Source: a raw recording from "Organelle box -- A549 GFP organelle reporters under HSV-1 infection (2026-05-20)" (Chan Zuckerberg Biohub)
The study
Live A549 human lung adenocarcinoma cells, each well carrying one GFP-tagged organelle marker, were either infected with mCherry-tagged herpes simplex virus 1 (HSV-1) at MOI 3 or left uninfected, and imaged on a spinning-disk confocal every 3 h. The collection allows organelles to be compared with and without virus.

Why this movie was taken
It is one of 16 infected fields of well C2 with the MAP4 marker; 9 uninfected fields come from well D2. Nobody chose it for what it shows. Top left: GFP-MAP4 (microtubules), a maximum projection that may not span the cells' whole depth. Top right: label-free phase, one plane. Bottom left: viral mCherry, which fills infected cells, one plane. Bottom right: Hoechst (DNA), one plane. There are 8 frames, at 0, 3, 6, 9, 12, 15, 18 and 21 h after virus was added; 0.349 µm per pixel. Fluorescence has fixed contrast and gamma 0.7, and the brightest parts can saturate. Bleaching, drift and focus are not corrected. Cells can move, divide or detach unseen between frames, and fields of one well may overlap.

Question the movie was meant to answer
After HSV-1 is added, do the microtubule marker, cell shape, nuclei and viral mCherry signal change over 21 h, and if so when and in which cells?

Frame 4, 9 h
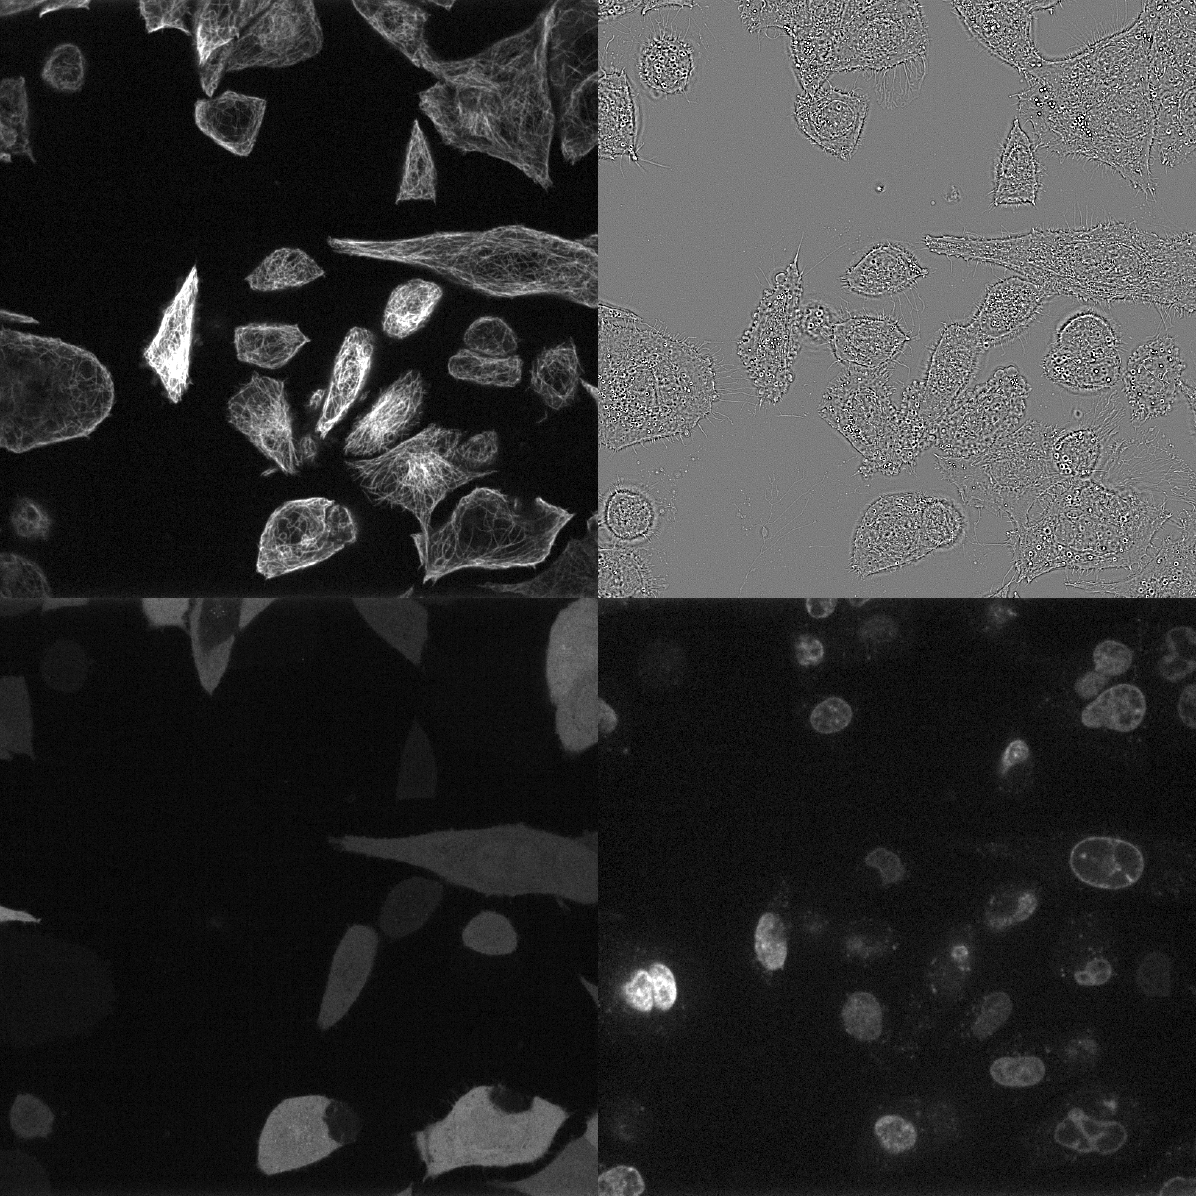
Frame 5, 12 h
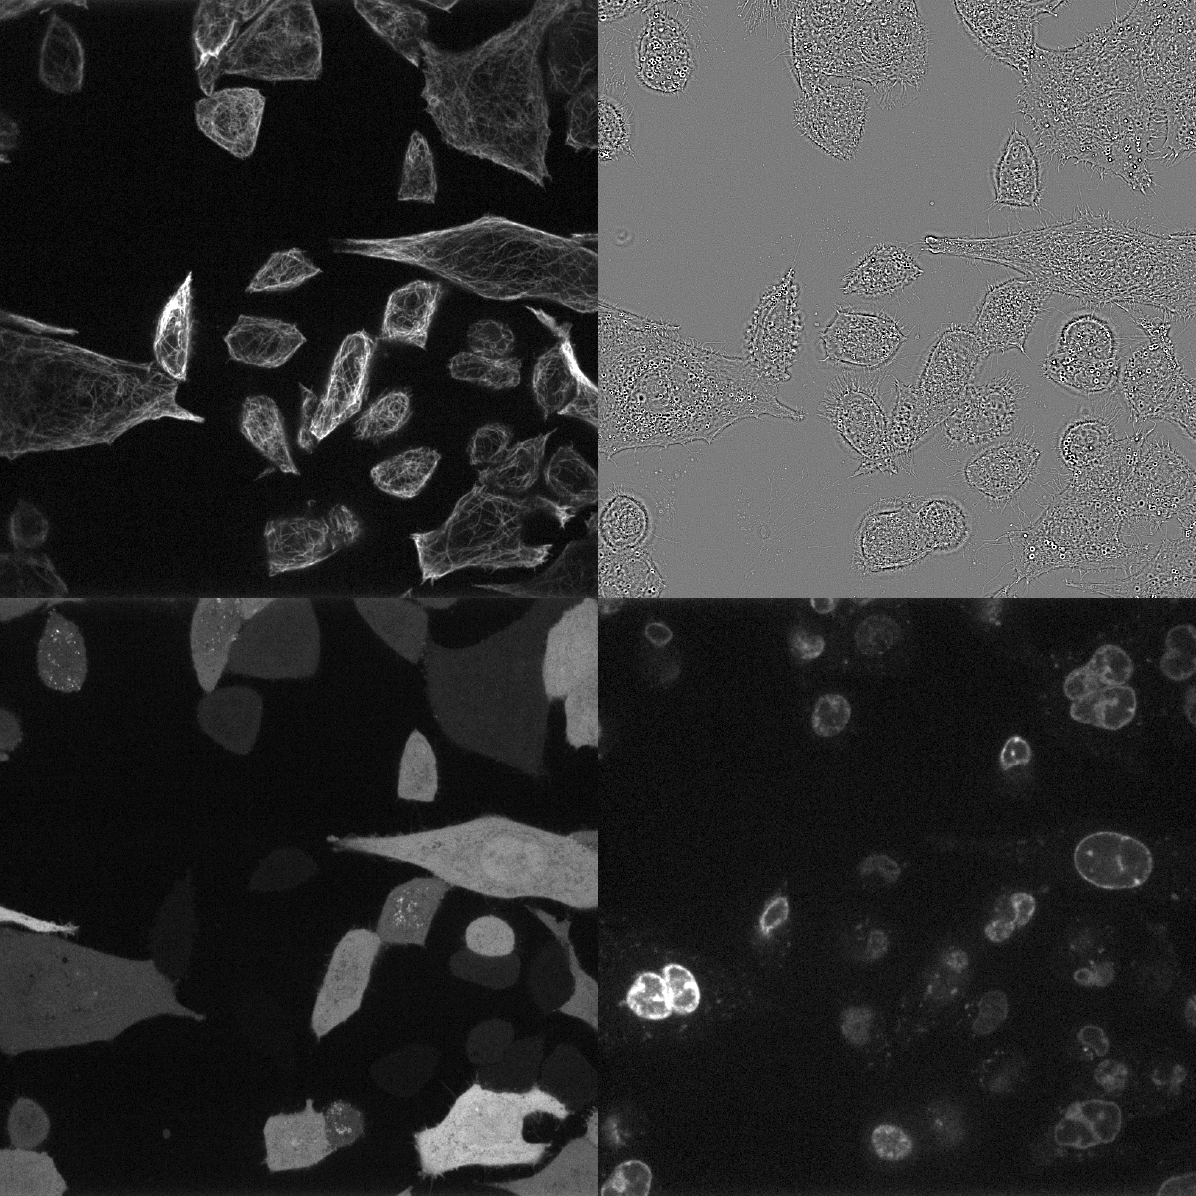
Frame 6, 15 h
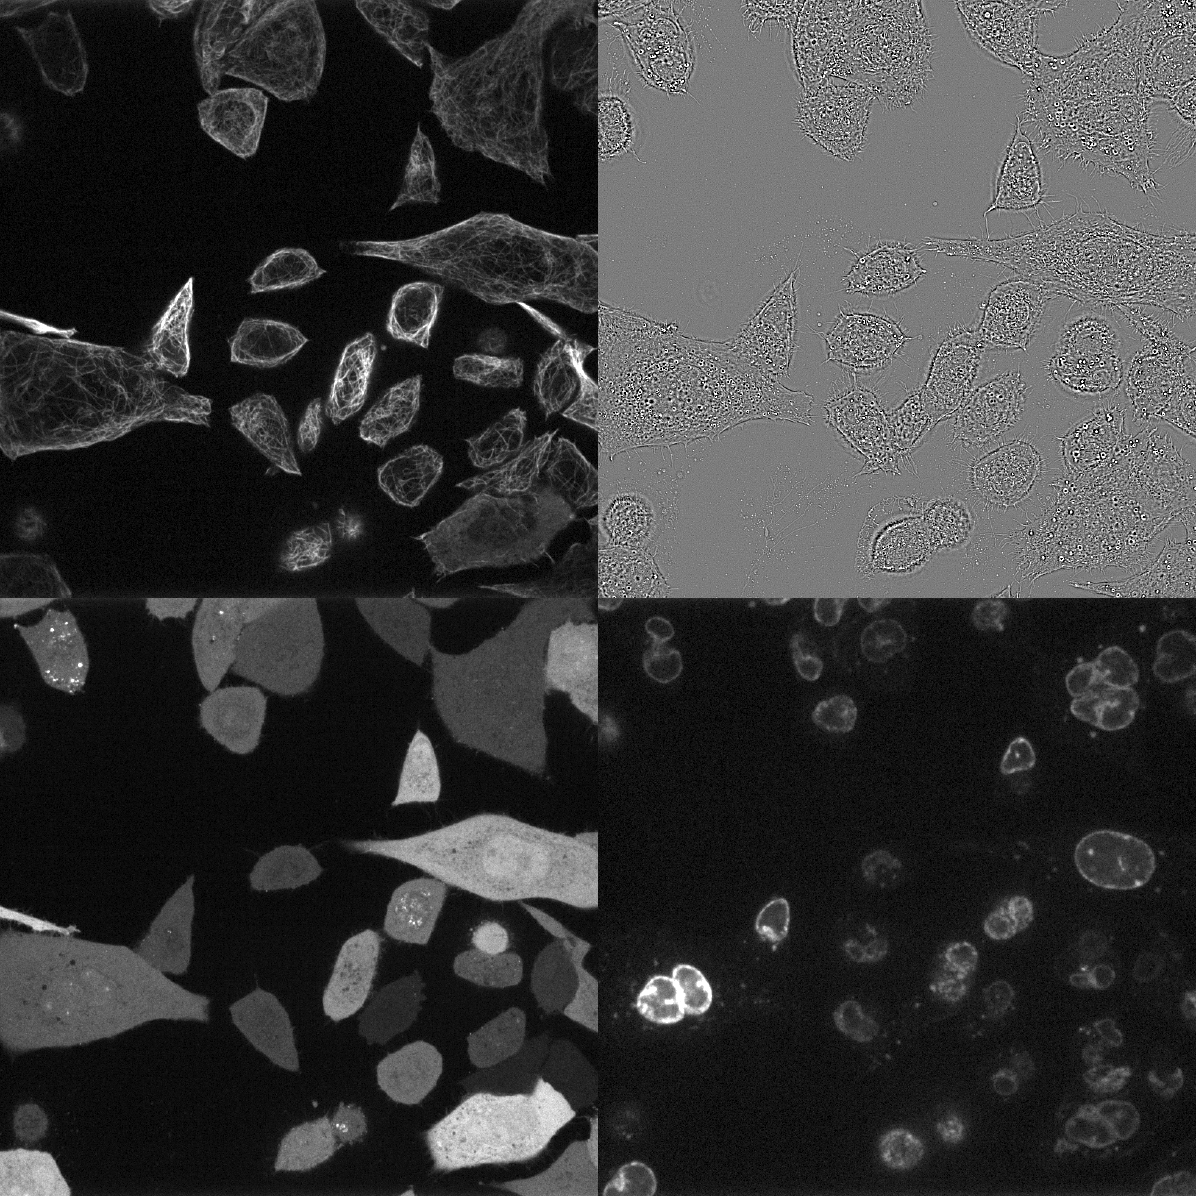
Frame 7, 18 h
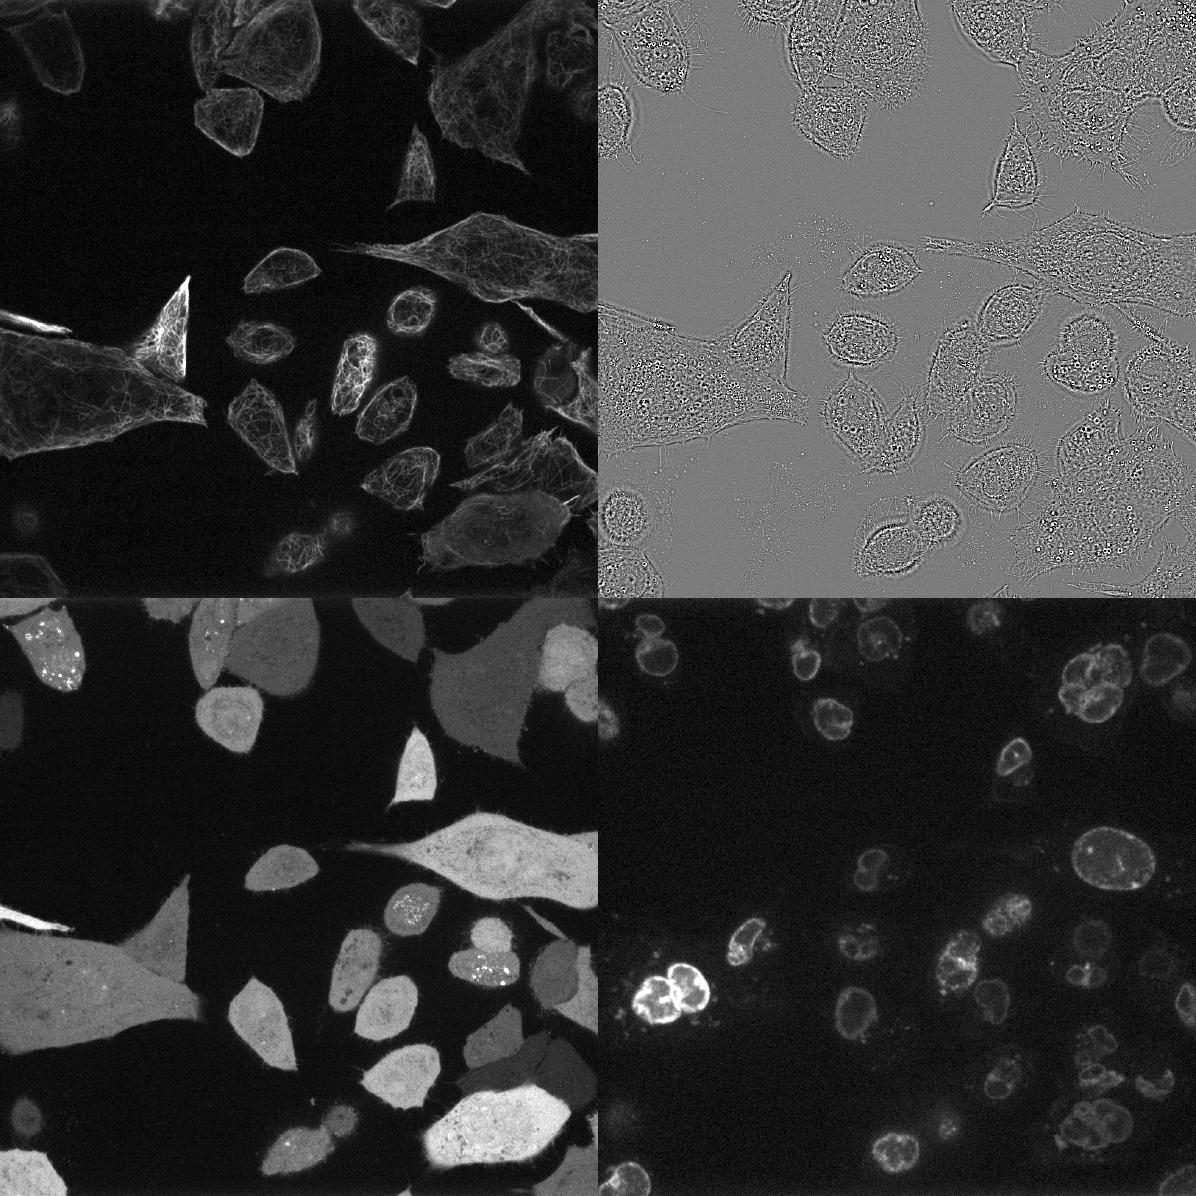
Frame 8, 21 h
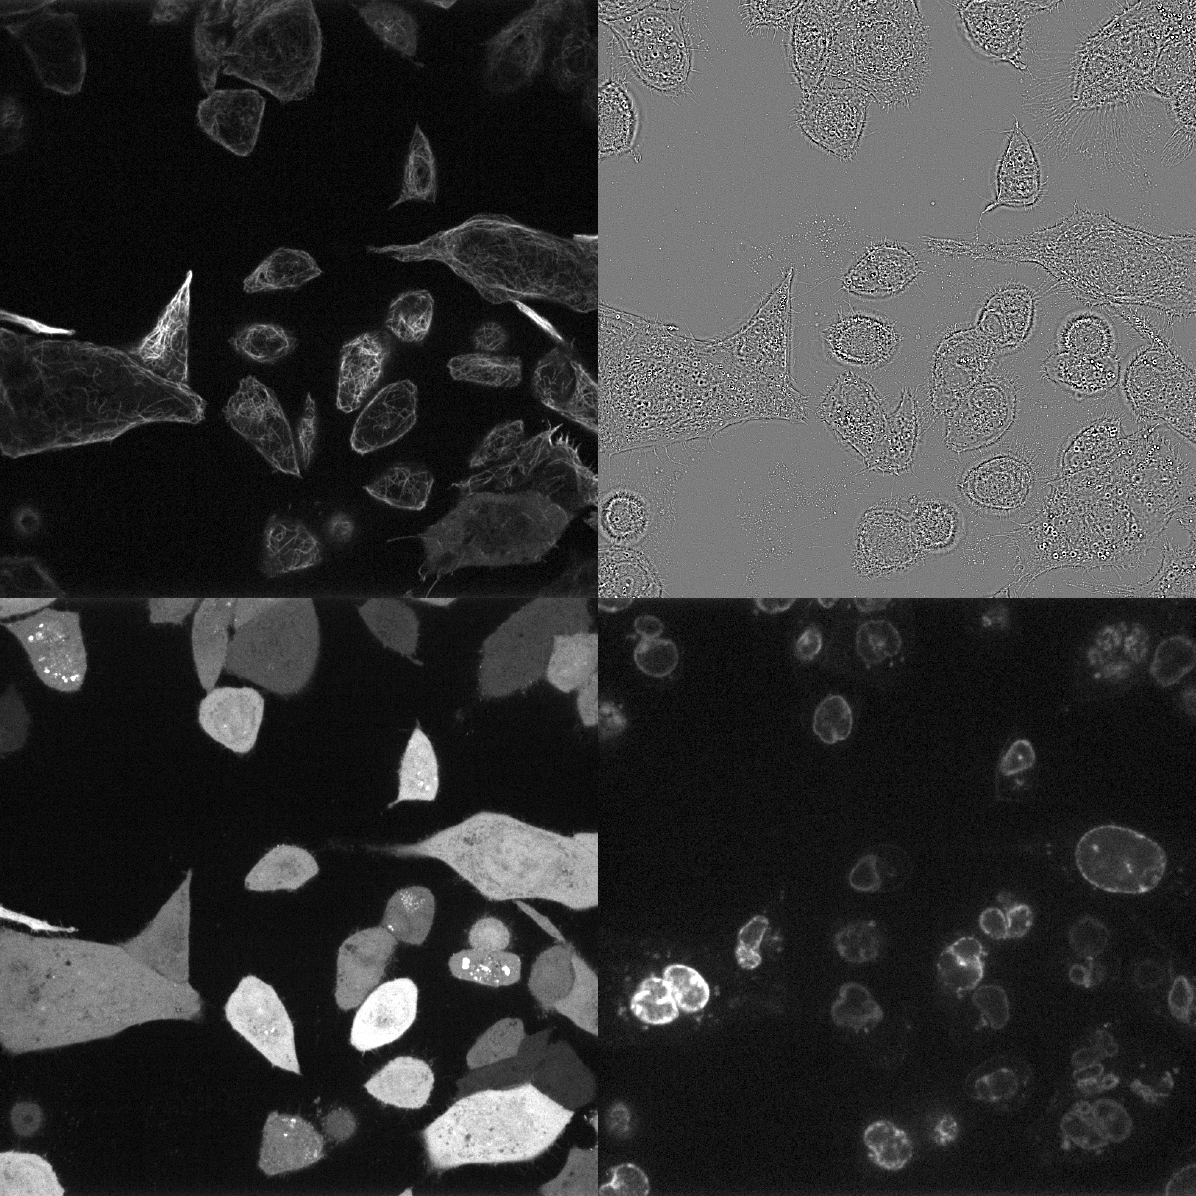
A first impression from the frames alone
Abrupt, lasting change of MAP4 from filaments to diffuse in one strongly infected cell. Seen: long filaments at 12 h are replaced by diffuse MAP4 at 15 h, and this persists to 21 h in a still-spread cell. The notes measured little change in area or total MAP4. An island cell with more mCherry at 21 h keeps its mesh. Known: cytoplasmic ICP0 dismantles microtubules in Vero cells. Inference: this could be a switch-like late step, or MAP4 could detach, for example by phosphorylation, from microtubules that survive. The marker alone cannot separate the two.

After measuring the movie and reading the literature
Microtubule-marker mesh turns to haze in few herpes-infected cells
In about 11 of roughly 157 herpes-infected lung cells at 21 h, all from one well, the microtubule marker had become an even haze with few sharp filaments, a change seen within one 3-hour interval in the cell first noticed, while most infected neighbours kept their mesh.

What is missing comes first. No tubulin marker was imaged, so disassembly and MAP4 detachment cannot be separated. ICP0 was not imaged. No sharp, time-matched uninfected field was found in the two opened, so dependence on virus is unproven. All infected fields are one well.

The observation is real. The large infected cell at the lower edge has a crisp GFP-MAP4 mesh at 12 h and an even haze at 15, 18 and 21 h. Texture steps from 0.40 to 0.19 and stays. Area is flat, summed projected brightness falls 12% and the gaps brighten. A maximum projection can blur overlapping layers and cannot measure total protein, but it is unlikely to create this: neighbours in the same projection stay sharp and filaments inside the haze are sharp. Phase shows a spread cell.

A few filaments survive and are bright. MAP4 can therefore still bind microtubules there, which favours disassembly over uniform detachment. That is inference.

The event repeats. By eye, unblinded, about 11 of about 157 cells are hazy at 21 h over four infected fields, with at least one in each. The earliest case is at 9 h. In one sharp uninfected field at 3 h, none of the 24 lowest-texture of 49 cells looked like this.

Several results cut against a tidy story. The texture score does not classify cells: 18 of 133 infected cells at 6 h and 25 of 49 control cells also score low because their meshes are dense or blurred. Projected GFP fell in one case at its change (23.0 to 14.9) and rose in two. One touching cell changed over two intervals (0.40, 0.30, 0.25). Loss is not load-driven in any simple way: correlations with mCherry are near zero at 12-18 h and slightly the wrong way at 21 h. Only one of six cells with a later frame partly regained filaments and one regained a few, so reversibility is not claimed. Hazy cells cluster in one field (p=0.018), but I chose that field after seeing it.

Known work covers the core. ICP0 dismantles microtubules in HSV-1-infected Vero cells (PMC2882321), and infected U2OS cells lose long filaments by 16 h (PMC9262197). What remains new is modest: a live, asynchronous, minority change in A549 cells with bright surviving filaments and, in two cells, rising viral mCherry afterwards.

Verdict: observation confirmed. 'Switch-like' holds for the target at 3 h sampling, not for every case. 'Late' fails generally, since one cell changed by 9 h. Cause unknown. Decisive tests: tubulin dye with GFP-MAP4 at minutes' spacing, sharp sparse uninfected controls to 21 h, and ICP0-mutant virus.

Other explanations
1. MAP4 detaches, e.g. by phosphorylation, from microtubules that survive: about 25%. For: same haze. Against: remaining filaments are bright. The deciding test (tubulin co-imaging) cannot be run here.
2. ICP0 as the specific upstream cause: about 35-40%. For: PMC2882321. Against: mCherry covers over 95% of GFP area by 15 h yet about 7% of cells are hazy at 21 h, some at mCherry about 12-33. mCherry is not an ICP0 measure, so this is weak either way.
3. Stress, calcium rise, injury or fusion in a cytopathic culture: about 30% as upstream cause. For: C_2_14 hazy cells lie closer than random (mean nearest neighbour 81 against 167 px, p=0.018; 5 of 34 cells), but that field was chosen after seeing it. Untested otherwise.
4. Also happens in uninfected cells at late times: about 15%; controls cannot exclude it.
5. Defocus or projection: under 5% for the target; higher for small, faint or edge cells.
6. mCherry bleed-through: under 2%; haze occurs in mCherry-dim cells and is absent in brighter ones.
7. Death in progress: under 10% for the target; later fate unseen.

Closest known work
Nearest: PMC2882321 (opened, passages). ICP0 dismantles microtubules in HSV-1-infected Vero cells, needed in infection and sufficient in transfection. Same: filament network lost cell by cell, signal dispersed. Differs: Vero; alpha-tubulin in fixed cells and live GFP-ICP0; routine in cells with cytoplasmic ICP0; dispersed tubulin in linear or globular bodies with ICP0. Captions of Figs 8 and 10 are closest.
PMC9262197 (opened, passages): U2OS, MOI 3, fixed; at 16 h a compact network with fewer long filaments. Same: late loss. Differs: population-level, fixed, tubulin. It cites HFF/Vero work on organising-centre breakdown, which I did not find or open.
Not opened, search excerpts only: PMC5405082 (rabies virus depolymerises microtubules), PMC6743305, PMC3229508, PMC10192331 (MAP4 phosphorylation and microtubule disruption, no HSV), PMC7539533 (HSV-1 temporal proteomics; MAP4 not checked).
Left as new: live GFP-MAP4 in A549 showing a minority, asynchronous change with bright survivors and no positive relation to mCherry level, in one well.

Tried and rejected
- Patch map and nucleus-centred threshold as automatic counters: rejected. At 6 h, before clear cases were seen, 18 of 133 infected cells fall below 0.25, and in the 3 h control 25 of 49 do; these are dense or blurred meshes. Texture works within a tracked cell, not as a cross-cell classifier, so no automated rise over time is shown (18, 14, 10, 14, 21, 22 at 6-21 h).
- Dependence on viral load: Spearman texture against mCherry -0.04, -0.10, -0.01 at 12, 15, 18 h (not significant) and +0.17 at 21 h (p=0.03, brighter cells slightly more textured), opposite to load-driven loss; texture is a poor classifier, so weak.
- Reversibility as a headline: 1 of 6 partial; its 18 h texture (0.28) never fell below 0.25 and it borders another hazy cell.
- Searches 24, 25, 29, 35, 36, 37 found no closer paper.

